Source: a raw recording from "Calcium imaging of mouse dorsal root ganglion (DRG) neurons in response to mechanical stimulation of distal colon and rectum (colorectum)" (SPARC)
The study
The authors keep mouse dorsal root ganglia (DRG) connected to the colorectum ex vivo and image sensory neurons while stimulating the gut mechanically, then chemically, to characterize colorectal afferents and map where they lie.

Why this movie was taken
It is one of many recordings, each of one ganglion under one stimulus; this one was not chosen for what it shows. It is the L1 ganglion of a female mouse, 17.5 weeks, zymosan group. VGLUT2 neurons express the calcium sensor GCaMP6f (brighter when calcium rises). The file name suggests graded colorectal distension (15 to 60 mmHg); onset times are not recorded. Only a small share of the ganglion's neurons serve the colon. Top: widefield fluorescence, reduced in size. Bottom: same field, aligned, each spot's rise over baseline relative to its surroundings (white 4%), lightly smoothed; it hides field-wide changes, and movement, focus shifts or debris can light it up. Rings or crescents there are probably dust on the optics. 175 frames, about 35 s (timed from this mouse's other recordings); one frame in 12 kept, so brief events can be missed. Scale not recorded.

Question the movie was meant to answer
Do any neurons in this ganglion change their calcium signal during the recording, and if so where and when?

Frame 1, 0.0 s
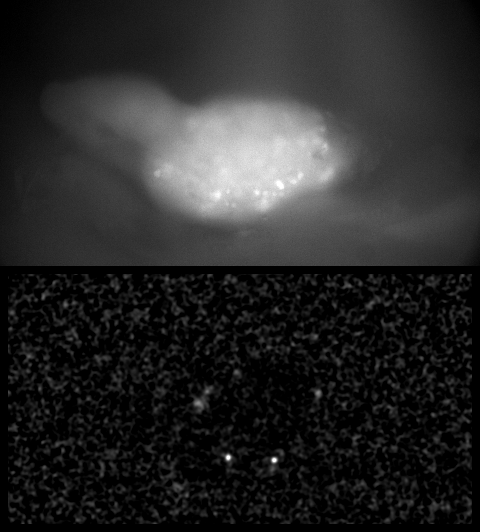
This L1 ganglion holds the cell bodies of sensory neurons, each sending one axon branch to the periphery and another toward the spinal cord. The dimmer trunk joining one end is probably the dorsal root or spinal nerve. VGLUT2 neurons, mostly glutamatergic afferents including many nociceptors, carry GCaMP6f. When colorectal stretch opens mechanosensitive channels in an afferent's endings, spikes travel to the ganglion and can invade the soma, where voltage-gated channels admit calcium. In colorectal DRG neurons imaged this way, GCaMP6f fell fast enough to separate single spikes up to about 4 Hz [PMC6513768], so a rise lasting seconds suggests repeated firing or a large calcium load. Graded distension would therefore pick out the few colonic neurons, and pressure thresholds could separate them. Zymosan, an inflammatory agent used to sensitize colonic afferents, may have altered their excitability.

At the start, most of the ganglion shows no local rise. The bright somata clustered along one margin mostly do not stand out in the change map, so their brightness probably reflects resting calcium, indicator level or damage rather than firing. Two small spots among them are already well above baseline, matching compact bright bodies, and a third, weaker spot lies at the end opposite the trunk; broader patches lie deeper in the ganglion. These may be neurons with ongoing activity or calcium that will later fall, but focus or motion could contribute, and nothing yet ties them to distension.

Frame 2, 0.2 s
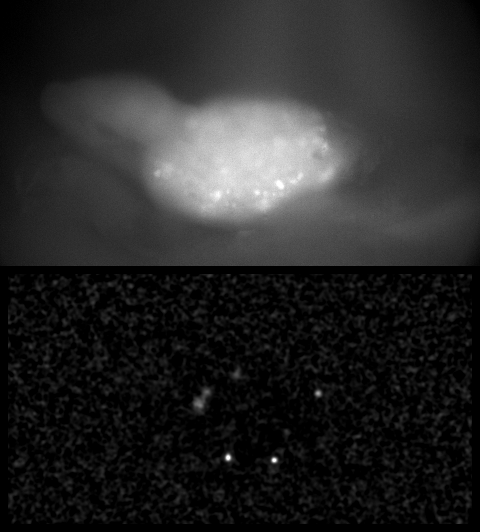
No neuron clearly begins or ends a calcium response over this fifth of a second. The two compact somata near the bright margin stay well above their baseline, and the paired patch deeper in the ganglion and the small spot toward the end opposite the trunk keep their places while the surrounding noise falls. That persistence makes random flicker an unlikely source for these signals. The compact spots fit single somata near focus, whereas the broader patch could be two neighbouring neurons blurred by overlying tissue.

A GCaMP6f signal held this long could come from repeated spiking that keeps admitting calcium, or from one earlier burst still being cleared, since somatic calcium outlasts the spikes; 0.2 s is too short to separate these. A fall over the next seconds would favour a decaying transient, though bleaching or focus drift would need excluding. No distension response can be identified yet.

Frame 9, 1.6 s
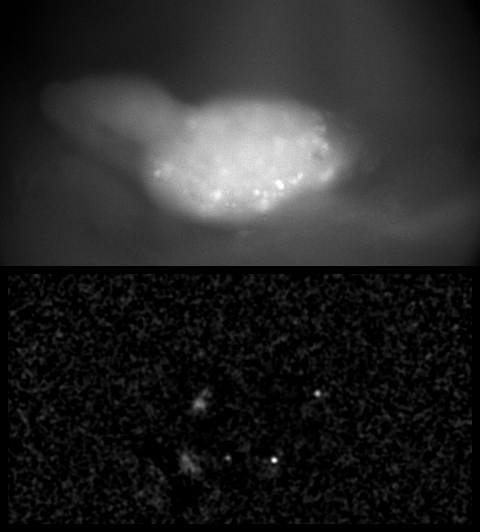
One soma in this ganglion is clearing calcium while another, at the end opposite the trunk, is still taking it up. The trunk-side compact cell of the marginal pair falls steadily from 0.2 s and has lost more than half of its rise by 1.6 s; its bright body nearly disappears in the raw image too. Its partner stays high and neighbouring bright bodies do not change, so bleaching or a general focus shift is unlikely. The fall is close to exponential, with a time constant of about 1.7 s. That is slower than a single-spike signal, so firing probably tapers off while pumps and internal stores remove a large calcium load.

The far-end cell goes the other way: its signal nearly doubles to a peak near 1.0 s, then starts to ease. A climb over most of a second would fit a spike burst adding calcium faster than it is cleared. The faint deeper spot and the fainter lobe of the paired patch both fade, while the stronger lobe holds.

Between 1.2 and 1.4 s a broad patch lights up near the margin toward the trunk. By 1.6 s it has darkened zones beside it and no distinct soma under it, so a local tissue shift is likelier than firing.

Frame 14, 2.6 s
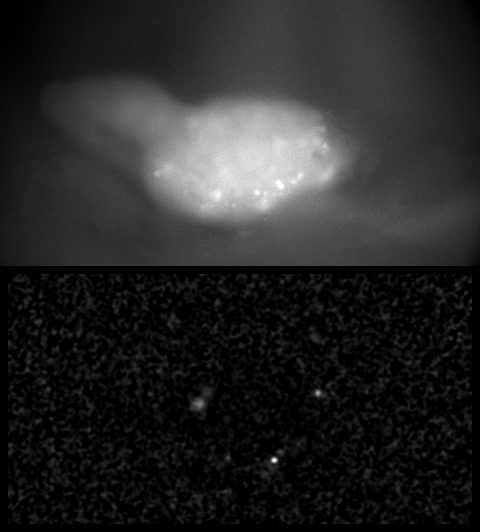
The two cells that were brightest in the first second go on clearing calcium, while the second marginal soma stays loaded. The trunk-side marginal cell falls further but still keeps about a quarter of its initial rise at 2.6 s, so the last of its load clears slowly. The far-end cell has also passed its peak and drops from about 5% to a little over 3%, as expected once firing slows and pumps and stores gain on calcium entry. The second marginal cell stays close to 6%, so these recoveries are cell-specific rather than a shared focus change.

In the paired patch, the stronger lobe holds while the fainter lobe has slipped to roughly half its starting level. Two neighbouring neurons with separate calcium histories would explain that better than one blurred cell.

The broad patch near the trunk-side margin fades into the background by about 2.2 s without ever resolving into a soma, which suits tissue settling after a small shift. No new response clearly begins, and nothing here resembles recruitment by distension.

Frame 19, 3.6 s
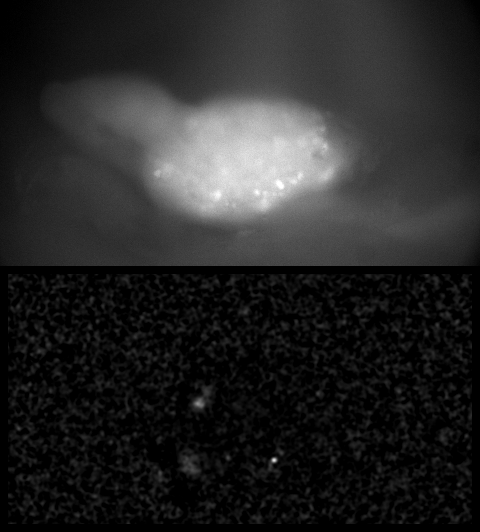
The soma at the far end, opposite the trunk, clears most of its calcium. Its signal weakens from 2.6 s and is only a trace from about 3.2 s. The second marginal cell now begins to fall as well, losing roughly a fifth of its rise by 3.6 s, while the stronger lobe of the paired patch holds. Losses that start at different times in different cells fit separate firing that slows or stops, with pumps and stores removing the calcium, better than a common focus change.

A new broad patch emerges near the trunk-side margin at 3.4 s and strengthens by 3.6 s. It could be a deep neuron or small group starting to fire, but motion is likelier: faint smudges come and go along this same edge from 2.8 to 3.2 s beside darkened areas, and no distinct soma brightens in the raw image.

The fainter lobe of the paired patch remains visible at its reduced level, so its earlier decline has stopped short of baseline; low-rate firing could hold it there. No distension response is identifiable.

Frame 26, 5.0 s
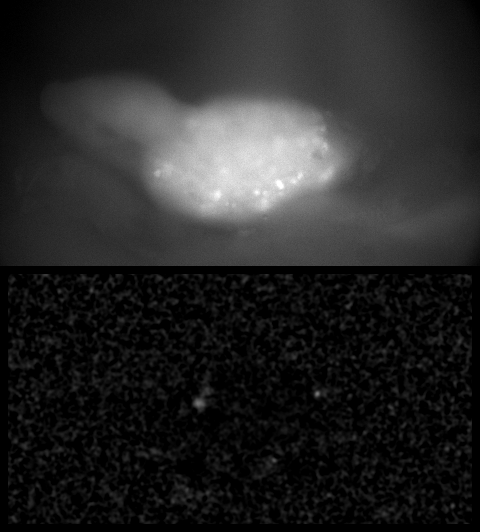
The last of the marginal pair now clears most of its calcium, while the cell at the end opposite the trunk gains signal again. The marginal soma dims from 3.6 s, falls fastest after about 4.4 s and is a faint remnant by 5.0 s. It outlasted its partner by more than two seconds, so firing probably continued longer in this neuron, or its calcium load took longer to clear.

The far-end spot is barely above noise at 3.8 s, distinct by 4.4 s and still present at 5.0 s, at about half the size of its first rise. It sits where the earlier far-end signal was, so the same neuron probably resumes firing, with several spikes adding calcium over a few hundred milliseconds. Nearby bright bodies at the ganglion's edge do not change with it, which makes slight motion a weaker explanation.

The broad trunk-side patch fades by about 4.6 s without resolving into a soma, so motion remains plausible there. The paired patch persists. Opposite changes in two cells are not coordinated distension recruitment.

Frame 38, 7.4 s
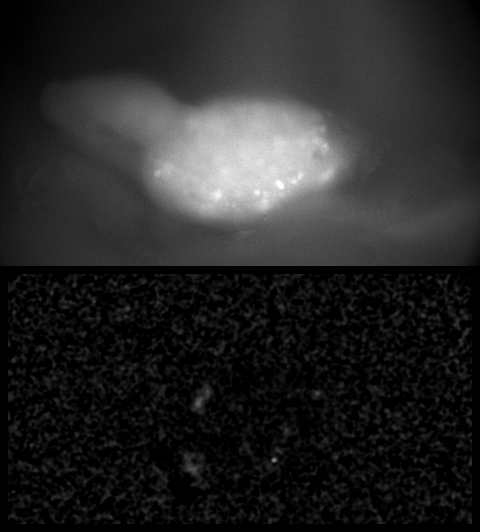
The second marginal soma takes up calcium again after nearly recovering. From a faint remnant at 5.0 s its signal is distinct by 5.4 s, peaks near 6.0 s at about 4% and then settles at 2–3% through 7.4 s. The rise is centred on the same small body that had just cleared, with no paired dark edge and no change in neighbouring bright bodies, so renewed spiking in the same cell is likelier than movement. Its fall at 5.0 s was therefore a pause, and a peak followed by a lower plateau would fit a burst that adapts to slower firing. Bleaching cannot explain a signal that comes back.

The far-end site holds until 5.4 s, then falls to near noise by 6.2 s, with only faint traces later, consistent with calcium clearance after a brief bout. In the paired patch, the lobe nearer the margin begins to weaken, leaving the two lobes more equal.

The broad trunk-side patch flickers at 5.8 s, vanishes, then returns by 7.4 s beside a darkened area. This repeated return without a distinct soma favours local tissue motion. Nothing yet ties any change to distension.

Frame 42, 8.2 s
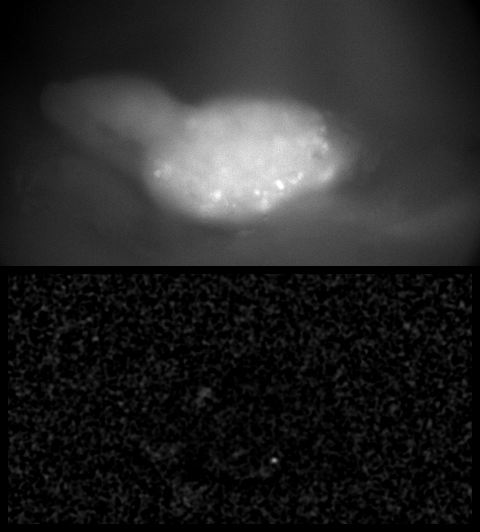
The tissue near the trunk-side margin most likely shifts and settles here, rather than a neuron firing. The broad patch there strengthens through 7.6 and 7.8 s, then almost vanishes by 8.0 s, and the darkened areas flanking it vanish with it. A GCaMP6f signal in a soma usually takes longer than 0.2 s to decay, and calcium clearance would not restore neighbouring dark zones at the same moment. The ganglion as a whole does not move measurably at this moment, so the shift is local; perfusion or gut movement could be pulling on this edge.

Deeper in the ganglion, the lobe of the paired patch nearer the margin has all but cleared by 8.2 s, while its neighbour stays at its earlier level. The decline had already begun and the adjacent lobe does not follow, so one of two neurons clearing calcium after prolonged activity explains it better than the marginal shift.

The compact marginal soma stays raised and looks slightly stronger at 8.0–8.2 s, so its signal outlasts the movement and remains a good candidate for ongoing firing. No group of neurons is recruited as distension might produce.

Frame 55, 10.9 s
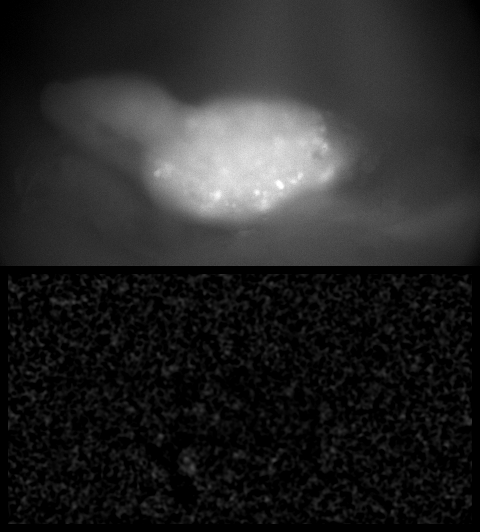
The deep and marginal neurons that had held calcium longest now let it go, each at its own pace. The remaining lobe of the deep patch, the one farther from the margin, holds until about 10.1 s and then fades over the next second; its partner lobe has been at baseline since before 9 s. The second marginal soma drifts down, gains a little again near 10.1 s and weakens to about 1% by 10.9 s, so it is nearly but not completely clear. Gradual losses at staggered times would suit firing that slows in separate neurons while pumps and stores remove calcium, although the overlap of the last two could be coincidence or shared input.

Along the trunk-side margin, a darkened zone present through 10.5 s gives way to a bright patch flanked by dark at 10.9 s, the sign of another local shift. Equally strong shifts there earlier left the marginal soma unchanged, so this one is unlikely to have hidden both signals.

A weak spot also appears among the marginal bodies at about 9.5–10.1 s. It is matched by a faint rise in the raw image and could be a small burst in another cell, but the moving edge is close by. No wider recruitment appears.

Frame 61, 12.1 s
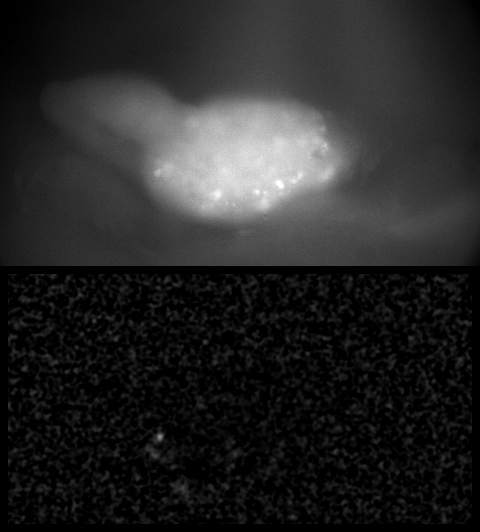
A small soma at the ganglion's trunk-side end begins taking up calcium. After a weak step near 10.9–11.1 s, its compact signal is faint at 11.7 s, clearer at 11.9 s and strongest at 12.1 s, lying on the flank of one of the bright bodies in the raw image. A build-up over about 0.4 s would fit several spikes, each admitting calcium through voltage-gated channels before pumps can clear it. A bright body that shifted would brighten on one side and darken on the other, but no matching dark side appears, and a second bright body close by does not change, so firing is the likelier cause.

The neighbouring margin does move. The broad patch peaks at 11.1 s and is lost by 11.5 s together with its dark flank, and by 12.1 s that place has itself turned dark, with new smudges beside it. Calcium clearance would not produce this reversal, and the soma's rise does not follow the patch: it grows after the patch has gone.

The deep lobe completes its loss by about 11.7 s. No wider recruitment is visible.

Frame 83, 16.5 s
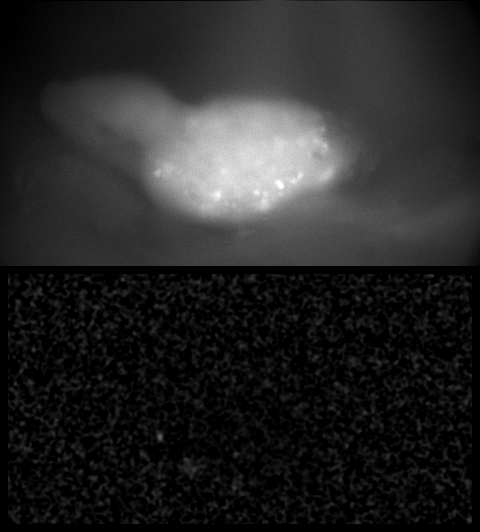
The small soma at the trunk-side end goes through a sustained bout of calcium entry, above baseline for over four seconds. Its signal grows from 12.1 to 12.9 s, dips at 13.5 s, reaches its highest level near 14.7 s, dips again at 15.3 s, makes a third, smaller peak near 15.7–15.9 s and is faint by 16.5 s. Three humps, one to two seconds apart, would fit successive spike bouts, each adding calcium before pumps and stores have cleared the last, with clearance prevailing once firing slows.

The humps do not track the moving margin: the soma is clear both when the smudges are present (14.3 and 15.1 s) and when they have nearly gone (12.9 and 15.9 s). Its signal stays round and in one place, and the bright body next to it does not change, so this is probably real firing. A broad patch does replace the darkened zone nearby at 16.5 s, but the soma is already falling by then.

Among the marginal bodies, the second marginal soma shows faint rises of about 1% near 13 and 14.7 s, close to the first two humps, and another spot is visible at about 13.7 s. These could hint at shared input but are too small to rely on. One strongly active soma is not evidence of graded recruitment by distension.

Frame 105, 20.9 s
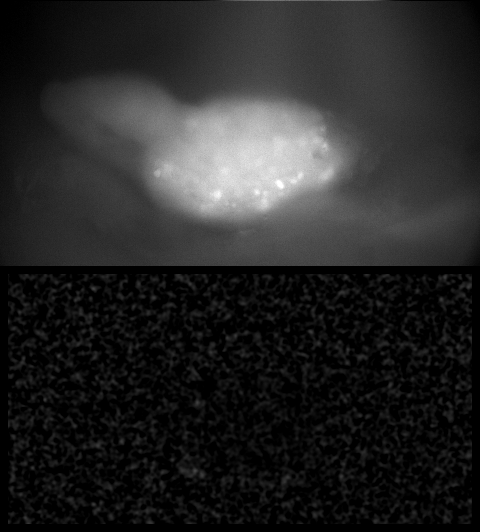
The small trunk-side soma returns to baseline, and the ganglion then goes quiet. The soma's faint remnant at 16.5 s is lost in noise by 17.3 s and does not return, as expected if spiking has stopped and pumps and stores have removed the last of its calcium. A shift out of focus could also end the signal.

From 17.3 to 20.1 s no soma holds a rise above the noise. At 20.9 s a weak, broad patch reappears at the trunk-side margin without a distinct cell, so tissue motion remains its likelier source. The soma stays dark this time, which suggests that its earlier signal was not simply tied to this movement and slightly favours real firing.

No sustained recruitment is visible. Distension may be absent here, or below threshold for the visible afferents; responding neurons could also be too deep to resolve, or respond too briefly to be caught.

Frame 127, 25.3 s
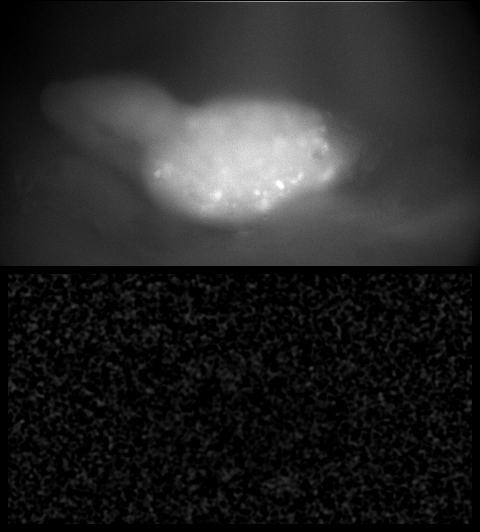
The ganglion's trunk-side margin most likely undergoes another slow tissue shift, while no soma shows convincing calcium entry. The broad patch there is weak at 20.9 s, nearly lost at 21.7 s, strong at 22.3–23.1 s, then fades through 24.5 s and is gone by 25.3 s. That timing alone could pass for a spike burst followed by clearance by pumps and stores. But the patch is elongated, has dark flanks that deepen and fade with it, and matches no brightening cell body in the raw image, so an edge sliding or tilting explains it better. Gut contraction, perfusion or distension itself could tug on the ganglion through its attached nerves, but the frames cannot say which.

The small trunk-side soma stays at baseline even during this stronger shift, modestly supporting real firing in its earlier signal. The faint haze elsewhere at 25.3 s is too close to noise to call a response, and no recruitment of afferents is visible.

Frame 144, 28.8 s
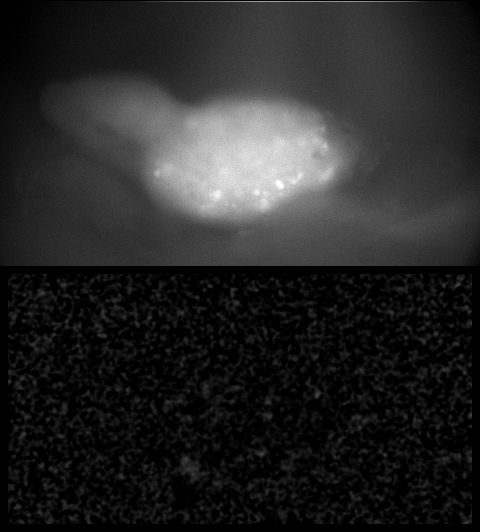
Two somata take up calcium modestly in this interval. The cell at the end opposite the trunk rises first: its compact spot emerges from about 25.5 s and reaches about 2% by 27–28 s, still present at 28.8 s. A small rise held for about three seconds would fit low-rate firing, in the place where this site was active in the first seconds of the recording.

The small trunk-side soma, quiet since about 17 s, adds one brief event. Its spot is absent at 26.8 s, clear by 27.2–27.6 s and gone by 28.2 s, with the same position and shape as its bout of 12–16 s but less than half the size. A single spike or very short burst could do this, because GCaMP6f falls within several hundred milliseconds when little calcium enters. Smudges along the nearby margin come and go at 26.4–27.0 s, so some motion is present, but a shift would be unlikely to reproduce the earlier spot so exactly.

Deeper in the ganglion, the lobe of the former paired patch farther from the margin also regains a faint signal from about 26.6 s, too weak to call firing. A weak patch beside a dark zone returns at the trunk-side margin by 28.8 s. With no pressure record, these small events cannot be tied to distension.

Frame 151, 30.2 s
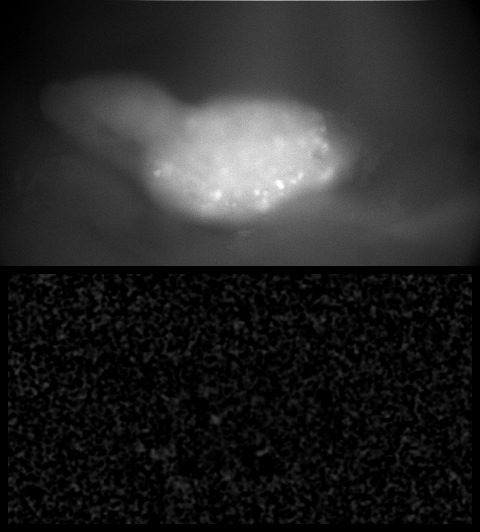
As one soma clears its calcium, another may be starting. The far-end cell, raised modestly at 28.8 s, fades after 29.2 s and is back at baseline by 30.0–30.2 s, as expected if its low-rate firing stops and pumps and stores remove the little calcium it holds.

In the ganglion's interior, a small spot emerges from noise between 29.4 and 30.0 s and reaches about 1% by 30.2 s. It could be an early spike-driven rise, but no soma visibly brightens there, and it needs to persist.

Among the bright marginal somata, a faint signal of about 1% is clearest at 29.0–29.4 s, then looks like a thin curved streak at 30.0–30.2 s with a darkened area beside it. A few spikes could raise it, but the streak looks more like a high-contrast edge shifting than a filled cell body.

The broad trunk-side patch dims by 29.2 s together with its dark flank, and diffuse smudges reappear nearby at 30.0 s, so movement probably continues. The small trunk-side soma does not repeat its brief rise, and no distension recruitment is visible.

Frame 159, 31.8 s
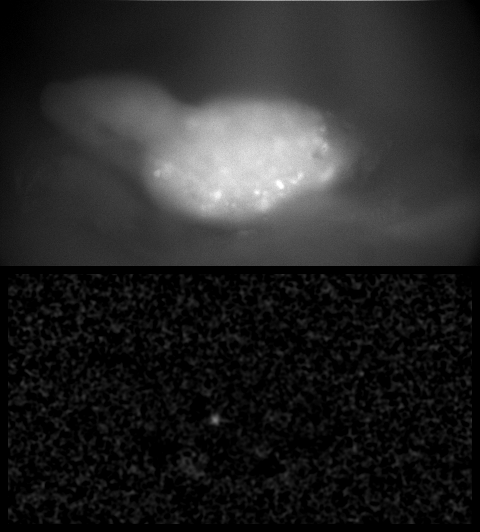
A neuron in the ganglion's interior is probably taking up calcium. The small spot that was just emerging at 30.2 s strengthens through 31.0 s, is brightest at about 31.4–31.6 s and remains high at 31.8 s. One spike would give a faster rise and then decay, so a climb lasting over a second suggests repeated firing, with each spike admitting calcium before pumps and stores clear the last.

The site stays fixed while smudges near the trunk-side margin disappear by 30.8 s and return by 31.2 s, so that movement does not readily explain it, and it lies away from the high-contrast marginal bodies. Its rise is only about 2% and is broader than the signals of the marginal and trunk-side cells, as expected for a deeper soma blurred and diluted by out-of-focus fluorescence; no soma stands out there in the raw image. It is therefore a convincing rise but a weaker one than the trunk-side soma's bout.

Sustained firing would suit a slowly adapting stretch-sensitive afferent, but without a pressure record, spontaneous activity is equally possible. No other neuron clearly joins it.

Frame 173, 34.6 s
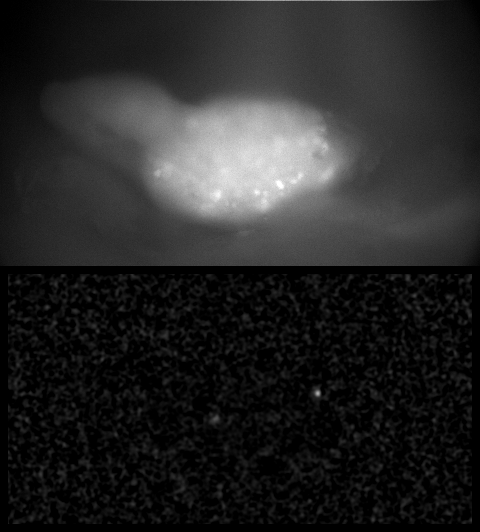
The neuron at the end opposite the trunk takes up calcium strongly again, while the interior responder slowly recovers. The far-end site is near noise at 32.8 s, distinct at 33.2 s and strongest around 33.6–34.2 s, when it reaches about 5%, then is weaker by 34.6 s. It lies exactly where this site was raised in the first seconds and, more weakly, near 27 s, so one neuron probably fires in repeated bouts. A rise within about 0.8 s and a short plateau would fit a spike burst. It sits beside small bright bodies at the ganglion's edge, but these do not change with it and no dark-flanked patch accompanies it, which favours firing over motion.

The interior soma holds through 32.8 s, then dims but remains visible at 34.6 s. Such a gradual fall suggests declining firing, with pumps and stores slowly removing accumulated calcium. A faint spot near the bright margin, at about 1% and beside a dark zone, is too weak to call.

Two staggered candidates could reflect afferents with different distension thresholds, but a site that was already active when the recording began is at least as well explained by spontaneous bouts.

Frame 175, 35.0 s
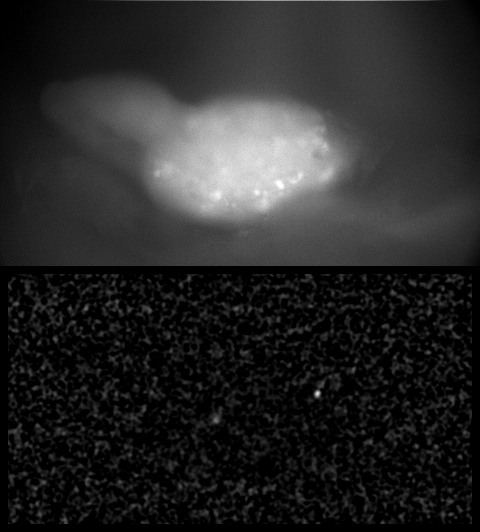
The two candidate neurons still hold calcium above baseline as the recording ends, and no others join them. The far-end site stays compact and bright through 34.8 and 35.0 s, so continued spiking could be keeping its calcium raised after the dip at 34.6 s. A slight apparent gain at 35.0 s coincides with stronger noise across the whole map, so it is not firm evidence of new firing. The interior soma remains a faint, fixed spot, consistent with slow clearance or low-rate firing about five seconds after it emerged.

Across the movie, the clearest calcium changes are in small compact cells: the far-end cell, active in several bouts; the trunk-side soma near 12–16 s; and the marginal pair, which cleared calcium early, one of them after a pause and renewed rise. The interior soma is a weaker but probably real response. Most of the ganglion shows no local response, as expected if few neurons serve the colon. Whether distension drove any of these remains unknown: the pressure timing is missing, some cells were active before the recording began, and neither late signal is seen to recover fully.

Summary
Colonic afferents have their cell bodies in this ganglion. Stretch can make their endings fire, and spikes that invade the soma admit calcium, which GCaMP6f reports until pumps and stores remove it. Here a few small sites changed by about 2–7% while most of the ganglion stayed at baseline. Several were already raised at 0.0 s. The trunk-side cell of a compact marginal pair cleared with a time constant near 1.7 s. Its partner fell by 5.0 s, rose again to 6.0 s and then declined to about 1% by 11 s. The far-end cell peaked near 1.0 s, had a smaller bout at 4–5.5 s, a weak one at 25.5–29 s and a strong one from 33 s. Of a deeper paired patch, the lobe nearer the margin was lost by about 8 s and the other by about 11.5 s. A trunk-side soma was active in three humps from about 12 to 16.5 s and briefly at 27.4 s. An interior soma rose from about 29.5 s. It and the far-end cell were still raised at 35.0 s. A broad patch at the trunk-side margin came and went with dark flanks, so it was probably local tissue movement.

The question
Yes for whether, where and when; not for why. Some neurons very probably change their calcium. The best rises are the trunk-side soma (12–16.5 s) and the far-end cell (to 1.0 s and 33–35 s), then the second marginal cell (5.0–6.0 s). Each brightens in one fixed spot, with no dark side, while neighbouring bright bodies stay steady. The first marginal cell is as large but shows a fall only, since its onset precedes the recording. The interior soma (29.5–35.0 s) is weaker but probably real; the deep lobes are less certain. None can be assigned to distension. A published protocol from this kind of preparation used four 5 s steps, and low-threshold afferents answered all four [PMC6513768]; no site here shows four graded responses, and there is no coordinated recruitment. In other recordings of this ganglion, the far-end site is active during mucosal shear and during distension at another focal level, and the trunk-side soma during shear. Ongoing activity, or cells sensitive to both stimuli, would fit.

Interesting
1. The far-end cell has four bouts in one place, two of them strong. One neuron probably fires repeatedly, either spontaneously or with stimulus steps. Confident it is one site, fairly confident it is firing. Recording before distension, with a pressure trace, and again after blocking sodium channels would test this.

2. Signals present at the start end at different times, from about 2 to 11.5 s, and one pauses and returns. Neurons probably differ in firing duration, perhaps after an earlier stimulus; clearance may differ too. Moderate confidence. Evoking equal spike trains by nerve stimulation would separate firing from clearance; comparing zymosan with control mice would show whether inflammation matters.

3. The trunk-side margin shifts repeatedly, at irregular intervals of seconds, without a matching movement of the whole ganglion in the first 11 s. Gut contractions or distension could pull on it through its nerves, or something could drift above it. Fairly sure it is not firing, unsure of its source. A calcium-insensitive reference fluorophore, with gut pressure recorded and then smooth muscle relaxed, would test it.

